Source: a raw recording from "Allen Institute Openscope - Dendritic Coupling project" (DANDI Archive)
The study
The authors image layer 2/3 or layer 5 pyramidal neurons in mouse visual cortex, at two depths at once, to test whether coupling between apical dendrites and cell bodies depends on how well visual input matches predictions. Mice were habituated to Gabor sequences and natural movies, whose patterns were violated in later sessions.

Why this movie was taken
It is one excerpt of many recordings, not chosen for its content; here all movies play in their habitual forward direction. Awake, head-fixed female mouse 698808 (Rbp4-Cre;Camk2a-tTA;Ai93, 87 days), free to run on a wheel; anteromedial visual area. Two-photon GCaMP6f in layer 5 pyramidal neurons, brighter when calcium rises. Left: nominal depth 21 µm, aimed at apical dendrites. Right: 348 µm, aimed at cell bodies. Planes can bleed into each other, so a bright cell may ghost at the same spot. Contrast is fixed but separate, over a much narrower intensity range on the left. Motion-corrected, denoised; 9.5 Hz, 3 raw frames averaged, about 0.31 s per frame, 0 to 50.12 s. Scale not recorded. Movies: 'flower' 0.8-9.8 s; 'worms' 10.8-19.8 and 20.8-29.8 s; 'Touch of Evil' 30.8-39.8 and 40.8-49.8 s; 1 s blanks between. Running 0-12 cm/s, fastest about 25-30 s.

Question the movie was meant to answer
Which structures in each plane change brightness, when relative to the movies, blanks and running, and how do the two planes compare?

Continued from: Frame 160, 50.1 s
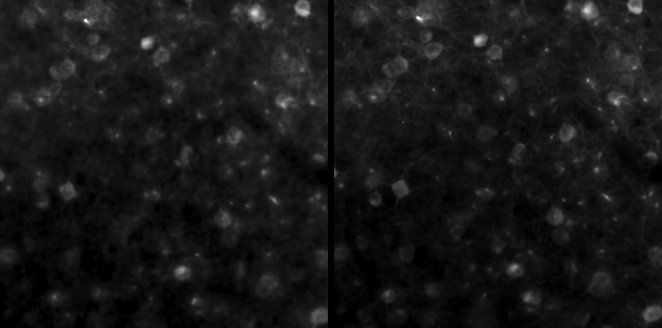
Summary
Layer 5 pyramidal neurons collect input on dendrites around the soma and on a tuft in layer 1; spikes admit calcium, which GCaMP6f reports. Here, activity stayed sparse and moved between cells, with brief overlaps near 7 s and 35.3 s. The broadest overlap ran from 40.3 to 41.3 s, when about ten of 86 tracked sites were active against about three on average. It began in a blank while the mouse was slowing and continued into the next movie. No comparable surge followed other onsets or offsets or accompanied the fastest running (about 25-30 s).

In stronger events, dendrites lit with their soma, probably invaded by spikes: the top-edge cell at 1.3, 6.9 and 33.4 s, the central cell at 18.3 s, the upper-left filled cell at 27.7 s and the left-edge cell at 39.7 s. Their thin branches faded within about a second, while somata generally cleared more slowly. The lower-centre soma was active during 'flower' (8.8 s), 'worms' (14.8 s) and 'Touch of Evil' (41.3 s), so it was not specific to one movie. A few somata, including the upper-left filled cell, stayed bright throughout, probably from heavy indicator expression.

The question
The movie answers this partly. In the deep plane, somata, dendrites and small spots changed individually during movies, blanks and running, and the number active did not track running speed. Repeated showings gave no more similar activity than time-shifted ones, for either 'worms' or 'Touch of Evil'. One cell kept a regular delay: the lower-left neuron began firing 6.1-6.3 s into 'flower' and both 'worms' showings (6.9, 17.0 and 27.1 s), but not 'Touch of Evil'. Two different movies share that delay, so it does not show tuning to 'worms', and chance remains possible. The crescent-shaped cell (12.9 and 48.5 s) did not repeat; the 23.3 s flare belonged to the neuron touching it.

The superficial plane copied the deep one at roughly 3% strength, and every detectable superficial event had a deep counterpart. Other recordings from this project, including later ones from this mouse, do show fine tuft branches with timing of their own. Here the superficial plane therefore probably carries almost only bleed-through. In primary visual cortex, almost every layer 5 tuft event was also seen at the soma, while about 40% of somatic events weakened on the way to the tuft [PMC6974354]. That coupling, and any effect of prediction on it, cannot be tested in this recording.

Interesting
First, the upper-left filled neuron lit far-reaching dendrites at 27.7 s but not at 43.2 s. Its soma stayed saturated for about two seconds in the first event and much less in the second, so spike number is the likeliest cause; inhibition or running state could contribute. Somatic recording with dendritic imaging, while silencing dendrite-targeting interneurons, could separate these.

Second, a hooked process beside the crescent-shaped soma lit at 30.3, 36.6-36.9 and 45.7 s while that soma stayed steady, in a blank and at different movie times. I am confident it is the same process. Another cell's dendrite is likeliest; a local dendritic event is possible. Sparse labelling and volumetric tracing would identify the parent cell, and faster imaging would show whether dendrite or soma leads.

Third, the overlap at 40.3-41.3 s joined cells that otherwise mostly fired apart, and two of them, a top-left spot and a soma below and right of the lower-centre cell, peaked together again at 49.8 s. Arousal, slowing, recurrent input or the end of the movie might recruit them. I am confident of the overlap but not of its cause. Many movie repeats, long gray periods, and running and pupil measurements could separate these influences.

